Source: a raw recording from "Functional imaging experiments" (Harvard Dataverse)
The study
Two-photon imaging of one mushroom body output neuron type per fly (MBON03, MBON04 or MBON22) in 27 head-fixed adult female Drosophila on an air-supported ball. Each has five 5-minute trials: alone, before, during, and 1 h and 2 h after a second fly enters. The first is the control.

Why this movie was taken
It is trial 5 of 5 for one MBON04 (beta'2mp-bilateral) fly, inferred from its label to be single-housed; the second fly entered 2 h earlier and is still present. Neurites express GCaMP6s and tdTomato. Three panels show one field: top, green, GCaMP6s; middle, dF/F, black (0 or less) through purple and orange to pale yellow (1 or more), F0 being each pixel's 20th percentile in this movie; bottom, magenta, calcium-insensitive tdTomato. Single plane, 0.311 µm/pixel, orientation unknown; 300 frames 1.00 s apart, each a mean of 8 raw frames, aligned on tdTomato and smoothed. Contrast is set per movie. No timed stimulus; walking and encounters are not shown. Drift, deformation and bleaching are uncorrected, so changes shared with tdTomato may not be calcium. The authors excluded the first minute because of a possible scan-onset effect. Not chosen for its content; may be uneventful.

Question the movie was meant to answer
Does calcium in MBON04 neurites change during the trial, where and when, and is any change absent from tdTomato?

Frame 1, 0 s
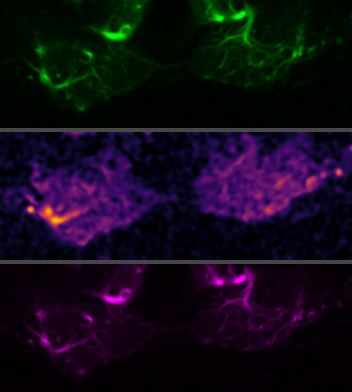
MBON04 neurons collect odour and state signals from Kenyon cells in the β'2mp zone of the mushroom body. From other work, each hemisphere has one such glutamatergic cell, with sparse dendrites in β'2mp and dense axons projecting to both sides (PMC4273437); in related output neurons, conditioning alters odour drive in either direction (PMC4416108). Here two branched arbors flank a probable midline, joined by a faint, thin neurite that fits the bilateral anatomy. Which branches are dendrites and which are axons cannot be settled from this plane, and each arbor may mix neurites of both cells. The trial asks whether calcium in these neurites fluctuates after two hours with another fly, as social experience might alter mushroom body output.

At the start, GCaMP6s sits modestly above its movie-wide low level throughout both arbors. The strongest elevation is in the thick outer neurite of one arbor and a small spot beside it, with weaker foci in bouton-like swellings at the other arbor's outer edge. By contrast, the brightest curved processes show little dF/F, and tdTomato is bright there too, so their brightness mainly reflects abundant label or thick neurite, not high calcium.

Such broad elevation could be real calcium activity in both arbors, but scan onset, later bleaching or drift could also produce it. One frame gives no time course, and tdTomato's change is still unknown.

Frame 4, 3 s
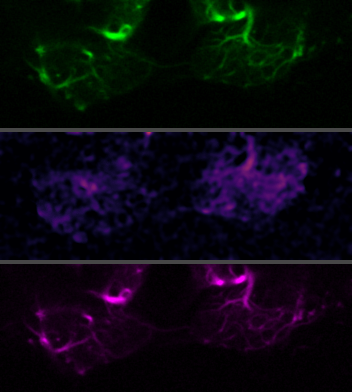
The MBON04 neurites lose GCaMP6s signal quickly from a high opening level, probably in large part as a response to scan onset. Mean elevation in both fine meshworks holds near 0.2 through the first second, drops by 2 s and is about a third to a half of that by 3 s, a pace that calcium clearance and GCaMP6s release could allow. The thick outer neurite, strongest at 1 s, is nearly at its low level by 3 s, as is the spot beside it. The outer boutons of the opposite arbor also lose some signal.

tdTomato dims only slightly in the same seconds, so bleaching or loss of focus, raised earlier, explains the drop poorly. However, this fly's four other trials, including the one alone, open with the same kind of fall in GCaMP6s relative to tdTomato, so the fall need not mark the end of spontaneous activity.

The decline is slightly uneven: the opposite arbor keeps a moderate elevation, and its thick stalk stands out from 2 s. tdTomato brightens in the stalk at 2 s as well, so a small sideways shift explains that strip better than local calcium handling.

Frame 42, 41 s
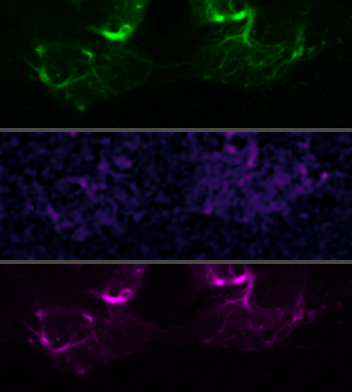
The MBON04 neurites keep losing calcium signal to a trough, then regain it in both hemispheres and fluctuate. GCaMP6s is at its low level in both meshworks from about 8 to 11 s, lifts slightly at 12 to 13 s, is lowest again near 16 s, and returns at moderate strength by 20 to 22 s. After a dip at 25 to 26 s comes the interval's largest rise, near 30 s, again on both sides but stronger in the arbor with the stalk. Bleaching or a one-way scan-onset decay cannot explain these rebounds. tdTomato stays steady through the recovery to 22 s. Bilateral recovery fits shared input or, since each neuron innervates both sides, activity in common cells.

The stalk and a few outer boutons of that arbor are also bright at 35 s while the meshwork stays modest. tdTomato brightens there by about as much, so this is displacement, which weakens the earlier case for local calcium handling further.

At 41 s these hotspots have faded and a weak, diffuse elevation remains, strongest in that same arbor. Tissue outside the neurites is slightly raised too, so part of it is probably not calcium.

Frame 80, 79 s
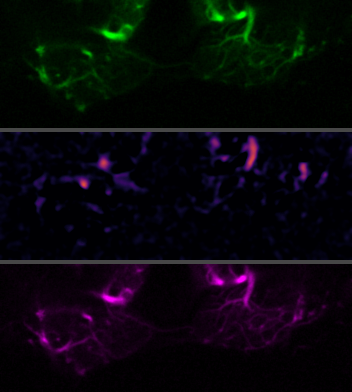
The MBON04 arbors settle into a low calcium level broken by brief rises that both hemispheres share. Their fine meshworks keep a modest GCaMP6s elevation through about 57 s, lose most of it on both sides by 59 to 60 s, and rise together at 67 s. They are nearly dark again at 71 to 72 s, recover weakly at 74 to 75 s, and are near their low level from 77 to 79 s. tdTomato changes by only a few percent and does not follow these steps, and the two arbors keep the same timing. Small fluctuations in common input or in the bilateral cells themselves therefore explain them better than focus, though each rise is small.

The sharp hotspots are probably not calcium. The stalk and outer boutons of one arbor light up at 54 s, fade by 60 s, and return at 79 s while the meshwork around them is quiet. At 79 s tdTomato changes too: the stalk looks broader, the outer boutons form a longer column, and the small loop in the opposite arbor fills in. The tissue has therefore shifted or deformed slightly, which strengthens the motion explanation for the stalk at 35 s. No localised calcium event stands out here.

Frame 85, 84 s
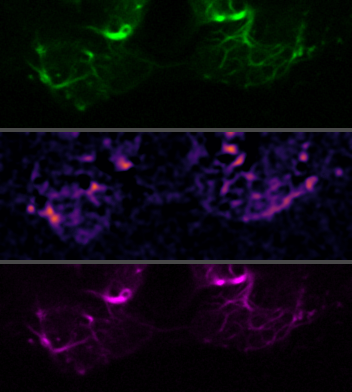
The MBON04 arbors first move, then show a possible rise in calcium. Between 81 and 82 s the hotspots change places abruptly: the stalk goes dark, while a lower branch of the same arbor and a thick outer neurite across the midline light up. tdTomato changes in the same step, with the stalk narrowing and the small loop reopening. The tissue has probably slid back after the shift seen at 79 s, perhaps because the fly moved, so this switch says little about calcium.

The change from 83 to 84 s is different. GCaMP6s elevation spreads through both fine meshworks, while tdTomato keeps the same shape without obviously brightening. Movement explains this poorly; shared input or activity in the bilateral cells is a better fit. However, tissue outside the neurites also rises slightly, and a broad flash at 80 s had faded by 81 s, fast for GCaMP6s. The rise must persist to count as a calcium event.

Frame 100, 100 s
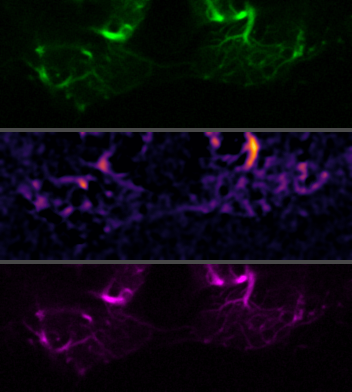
The MBON04 neurons probably hold a raised calcium level in both hemispheres from 84 to about 93 s, the most sustained rise since the trough. The elevation seen at 84 s strengthens at 85 s, eases at 86 to 89 s without returning to its low level, and peaks again near 92 s. At 92 s GCaMP6s fills both meshworks, along with the outer boutons of one arbor and the thick outer neurite of the other, while the gap between the arbors stays dark. It eases by 95 to 97 s, a plausible decay for GCaMP6s, and returns more weakly at 98 to 99 s. tdTomato changes by only a few percent while the two arbors rise and fall together, so shared input or activity in the bilateral cells explains this better than movement. The rise seen at 84 s has therefore met the test of persisting.

At 100 s the stalk is strongly elevated, but tdTomato shows it thicker and brighter too, with the small loop across the midline altered. The tissue has moved again, so this hotspot is not good evidence for calcium, although moderate elevation remains in the meshworks.

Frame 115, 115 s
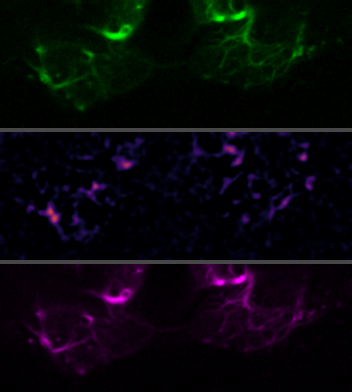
The MBON04 arbors fall to low calcium and then make two weak bilateral rises. GCaMP6s elevation in both meshworks is nearly gone by 101 to 103 s, returns modestly at 105 s with the gap between the arbors dark, and is lower at 107 s. The second rise, at 110 to 111 s, is the clearer one: GCaMP6s climbs by roughly a tenth relative to tdTomato in both arbors, and tdTomato itself does not brighten in the meshworks. Both arbors are low again by 113 to 114 s. Shared input or activity in the bilateral cells is the likely source of both.

At 110 s the signal is strongest along the lower outer branch of one arbor and the thick outer neurite of the other, the pair that lit up when the tissue slid at 82 s. Position adds to the contrast of those strands but does not explain the meshwork rise.

The stalk brightens at 100, 107 and 113 s but not at 110 s, and tdTomato in the stalk follows, so the tissue keeps shifting slightly. By 115 s tdTomato also shows different fine branches below the stalk, and the remaining hotspots say little about calcium.

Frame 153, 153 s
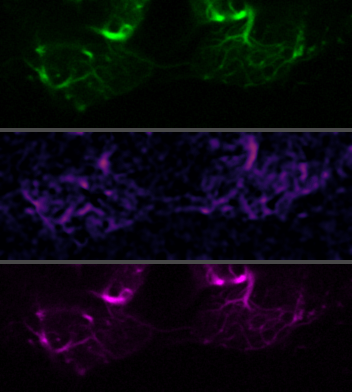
The MBON04 neurons hold a modest calcium rise, stronger in one arbor, and then drop and recover on both sides. GCaMP6s elevation spreads through the fine meshwork around the thick outer neurite from 121 s, wavers at 125 to 130 s, and is steady from 131 to 143 s. tdTomato there stays flat. The opposite arbor shares the earlier rise but is only weakly raised after 130 s, mainly along its lower outer branch. In the first arbor the elevation is concentrated toward its outer side, so some branches may receive more input or respond more strongly, although a tilted plane could contribute.

The signal then falls in both arbors, and by 148 to 149 s both meshworks are nearly dark. The stalk and curved process stand out, so the tissue has shifted slightly, but tdTomato in the meshworks changes by only a few percent while GCaMP6s falls well below it. This is probably a real loss of calcium in both hemispheres.

By 151 to 153 s elevation is back on both sides to a similar degree, and it holds while the tissue moves between those frames. Shared input or activity in the bilateral cells explains this recovery better than a plane change, which mainly sharpens the individual branches and the midline neurite.

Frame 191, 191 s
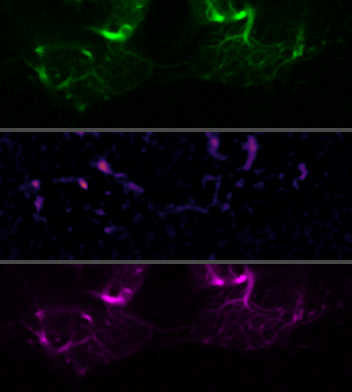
The MBON04 arbors fall from moderate to low calcium together, rise together twice, and fall again. GCaMP6s elevation still fills the meshwork around the thick outer neurite at 159 s, while the opposite meshwork is already weaker, and both stay low from about 163 to 169 s. Within a second, at 170 to 171 s, both meshworks brighten. They dim at 172 to 173 s and rise again at 176 to 177 s, still on both sides. By 178 s the opposite meshwork has begun to fade first, leaving the arbor with the thick outer neurite brighter. Both are very low at 184 s, lift weakly at 186 to 189 s, and are almost dark at 190 to 191 s. Relative to tdTomato, GCaMP6s moves by about a tenth or more at the main steps, so bleaching and focus explain them poorly.

The stalk is elevated at 153, 178 and 191 s, and tdTomato shows similar branches at 153 and 191 s, so the tissue is in nearly the same position at both times. Yet the meshworks are raised at 153 s and dark at 191 s, which fits changing activity in bilateral cells or in their shared input. The remaining spots and faint midline strand at 191 s probably reflect displacement.

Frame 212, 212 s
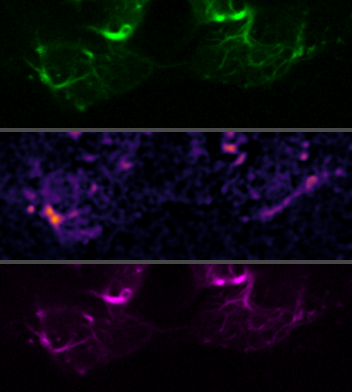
The MBON04 neurons fall into the deepest calcium trough since the first 20 s, in both hemispheres at once, and then recover. From 191 s GCaMP6s keeps dropping, and between 193 and 198 s both meshworks, the thick outer neurite and the outer boutons are at their low level. GCaMP6s falls to about 16% below its typical level relative to tdTomato. tdTomato dims by less than a tenth, and only after the fall has begun. Loss of focus therefore explains part of the dimming at most, and lost shared input or inhibition of the bilateral cells is more likely.

At 199 s the tissue jumps. The stalk, the upper edge of one arbor and the midline neurite flare, and tdTomato brightens in the same places, so the flare is displacement. The tissue also sat to one side of its usual position for much of the trough, which could mean that the fly changed posture, but behaviour is not shown.

Calcium signal then climbs back in both arbors by 201 to 203 s and, after a slight dip at 205 s, reaches a moderate bilateral level at 206 to 207 s. At 212 s it is stronger around the thick outer neurite. That neurite is bright while tdTomato there gains only a little, so calcium probably contributes as well as position; the lower outer branch across the midline is more suspect.

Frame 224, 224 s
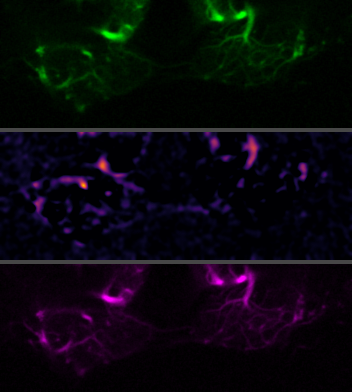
The MBON04 neurons keep a moderate calcium level that favours one arbor, then lose it on both sides. The meshwork around the thick outer neurite dips slightly at 214 to 215 s, brightens at 216 to 218 s and stays raised through 221 s. tdTomato there does not brighten. The opposite meshwork is much weaker, but it dips at 215 s and lifts at 216 to 218 s in step with the first. Both then fall together, and by 223 to 224 s GCaMP6s is low in each, lowest in the weaker arbor. The matched timing suggests input shared by both sides, or activity in the bilateral cells, with unequal strength in this plane.

The thick outer neurite is bright at 212 s and again from 216 to 221 s, where GCaMP6s rises far more than tdTomato. Its signal is therefore probably calcium sharpened by position. The stalk is different: it stands out at 214, 222 and 224 s, and tdTomato brightens in it by nearly as much. By 224 s the small loop has filled in and the outer neurite has changed shape as well. The stalk and the remaining curved and midline strands at 224 s probably reflect displacement.

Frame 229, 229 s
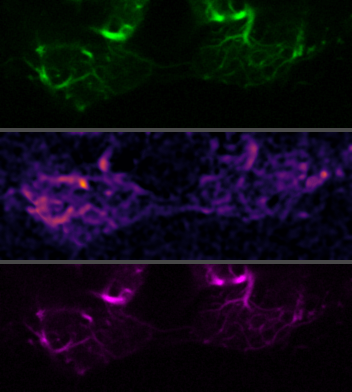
The MBON04 neurons begin a real calcium rise in both hemispheres at once. Both arbors are nearly dark at 226 s, and at 227 s only small hotspots appear around the outer neurite. GCaMP6s elevation then spreads through both meshworks at 228 s, and by 229 s it fills branches on both sides and the strand between them. Relative to tdTomato, GCaMP6s climbs by about 16% of its typical level in each arbor between 226 and 229 s, with no lead that one-second sampling can detect. The arbor with the thick outer neurite looks brighter mainly because it started from a higher level.

The stalk and upper-branch hotspots of 224 s are back at 229 s, so the tissue has moved part of the way back toward that position, yet meshworks that were dark now glow without matching tdTomato brightening. This makes calcium a better explanation than displacement, though those recurring hotspots and the midline strand remain suspect.

A simultaneous rise fits shared input or firing in cells that serve both sides. The difference in level may reflect uneven input, or the plane's tilt.

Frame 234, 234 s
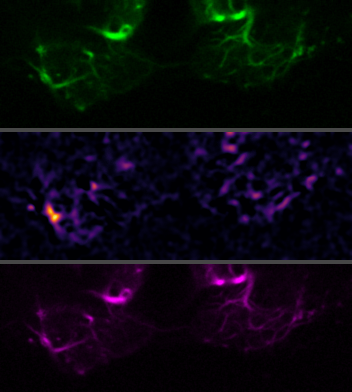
The MBON04 neurons sustain the calcium rise in both arbors through 234 s, with a gradual decline and a partial return. GCaMP6s elevation is strongest at 229 to 230 s, eases at 231 to 232 s, recovers at 233 s and is still raised at 234 s. The opposite meshwork follows the same course at a lower level. tdTomato drifts down slightly over these frames, so relative to it the 233 s return is about as large as the 229 s peak. Persistence for some seven seconds without tdTomato brightening strengthens the calcium reading. The common course fits shared input or activity in the bilateral cells.

Movement mainly changes which strands look sharp. The stalk and upper-branch hotspots fade by 232 s as the tissue shifts, which makes the dimming look more abrupt than it is in the meshworks.

At 234 s the thick outer neurite lights up strongly while the meshwork around it is patchy. tdTomato shows the nearby loop more clearly and reshaped branches in both arbors, so the tissue has slid again. Position therefore sharpens this spot, and it should not be read as an event separate from the meshwork rise.

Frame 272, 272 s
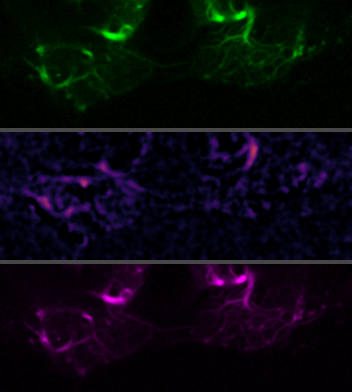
The MBON04 neurons produce a strong bilateral calcium rise at 236 to 239 s, then a second one, near 259 s, that favours the arbor with the thick outer neurite. At 237 to 238 s GCaMP6s fills both meshworks to a similar degree, about 14% above its typical level relative to tdTomato, which does not brighten. The elevation then falls away on both sides and is low by 243 to 246 s, lowest in the opposite arbor. Such matched change fits shared input or activity in the bilateral cells.

From 258 to 261 s the meshwork around the outer neurite fills again, including the spaces between resolved branches, whereas displacement tends to leave narrow strips and dark gaps. The opposite meshwork rises less, then reaches its own modest peak at 262 to 263 s as the first is falling. Both drop by 265 to 266 s, when the stalk flares with tdTomato because the tissue has moved. Uneven input to branches, added to a shared drive, would fit, though a tilted plane or focus change could contribute.

A weak bilateral lift, at 268 to 270 s, follows. By 272 s weak elevation traces the upper edge and outer neurite, but tdTomato shows reshaped branches too, so much of that detail is probably another plane shift.

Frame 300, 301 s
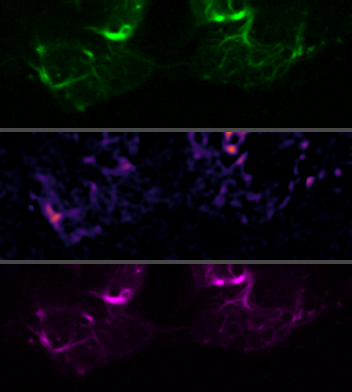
The MBON04 neurons end the trial with two clear calcium rises in both hemispheres and a smaller one between. GCaMP6s climbs through both meshworks from 277 to 279 s, persists to 280 s and is gone at 281 s, with tdTomato showing a similar position at 277 and 281 s. After a low at 285 to 286 s, a modest rise at 288 to 289 s is stronger in the opposite arbor, reversing the usual bias. It fills that meshwork, so it is not only the stalk shifting. The largest rise of this stretch runs from 295 to 297 s and is nearly equal on both sides. It has eased by 301 s but remains above the earlier lows. tdTomato does not brighten enough to account for these rises, although its slow fading makes late ratios look somewhat higher. Shared input or activity in the bilateral cells fits best, and the bias toward one arbor is not fixed.

The stalk flare that recurs within these rises partly reflects displacement, since tdTomato brightens there too.

Overall, the trial supports small, recurrent, bilaterally synchronous calcium fluctuations with two deep troughs. Without recorded encounters, none can be tied to the second fly.

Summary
MBON04 neurons collect Kenyon cell input in the β'2mp zone. From other work, each hemisphere has one such glutamatergic cell, with sparse dendrites and dense axons projecting to both sides (PMC4273437). Here both arbors began with raised GCaMP6s, which fell to a low by about 8 s and again near 16 s, then recovered by 20 to 22 s. Small, irregular rises followed, mostly in both hemispheres at once: near 30 s, 84 to 93 s, 110 s, 121 to 143 s (mainly the arbor with the thick outer neurite), 151 to 153 s, 170 to 177 s, 216 to 221 s (the same arbor), 228 to 239 s, 258 to 263 s, 277 to 280 s and 295 to 297 s. Between them came shared lows, the deepest after the opening at 193 to 198 s. Slight tissue movement made the stalk look active by displacement. Input common to both sides, or activity in cells that innervate both, probably drives the changes, but no input was recorded.

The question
Yes, GCaMP6s probably changes. Approximate GCaMP6s/tdTomato ratios in the two meshworks move through a range of roughly 30% after the first minute. They track each other closely (correlation about 0.84, no delay at 1 s sampling), and tdTomato shape explains only about a fifth to a quarter of the variation. The clearest cases are the bilateral trough at 193 to 198 s and the jump from 226 to 229 s, about 16% in each arbor. Frames in nearly the same position differ: the arbors were raised at 153 s, low at 191 s and high at 229 s. The stalk hotspot follows tdTomato and is not evidence of calcium, whereas the thick outer neurite changes well beyond tdTomato. The opening fall recurs in this fly's four other trials, including the one alone, so it probably reflects scan onset. tdTomato fades by about a tenth after the first minute, which inflates late ratios, and focus changes could still contribute. The other trials, including the one alone, show fluctuations of similar size and synchrony, so this movie gives no evidence of an effect of the second fly.

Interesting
1. The two arbors fluctuate together. Each MBON04 cell sends axons to both sides, so one cell's activity could appear in both arbors, or both cells could share input. Confidence is high for synchrony and moderate for the cause. At 120 to 143 s and 200 to 260 s one arbor sits about 4% higher, and near 30 and 288 s the other does, so uneven input or plane tilt may add to the shared signal. Volumetric ratios while silencing one of the two cells would test it.

2. The arbors shift by a fraction of a micrometre along the midline-crossing axis, usually in opposite directions, over a continuous range and often within 1 s. The largest jump, at 199 s, comes as the deepest later trough ends. Confidence is high for displacement and low for its cause, which could be fly movement or scanning. Shift size does not predict calcium overall. Comparing tdTomato shape with ball rotation and body video would test whether the trough at 193 to 198 s belonged to a behavioural change.

3. The relative change is largest along the outer margins, including the thick outer neurite (about 1.6 times the meshwork), and smallest near the bright curved processes (about 0.2 times). Neurite brightness alone does not predict it. The curved processes may be trunks with little calcium entry. Confidence is low, since detector saturation or out-of-focus light could damp their changes. Imaging at lower gain during odour stimulation, with synaptic markers, would test it.

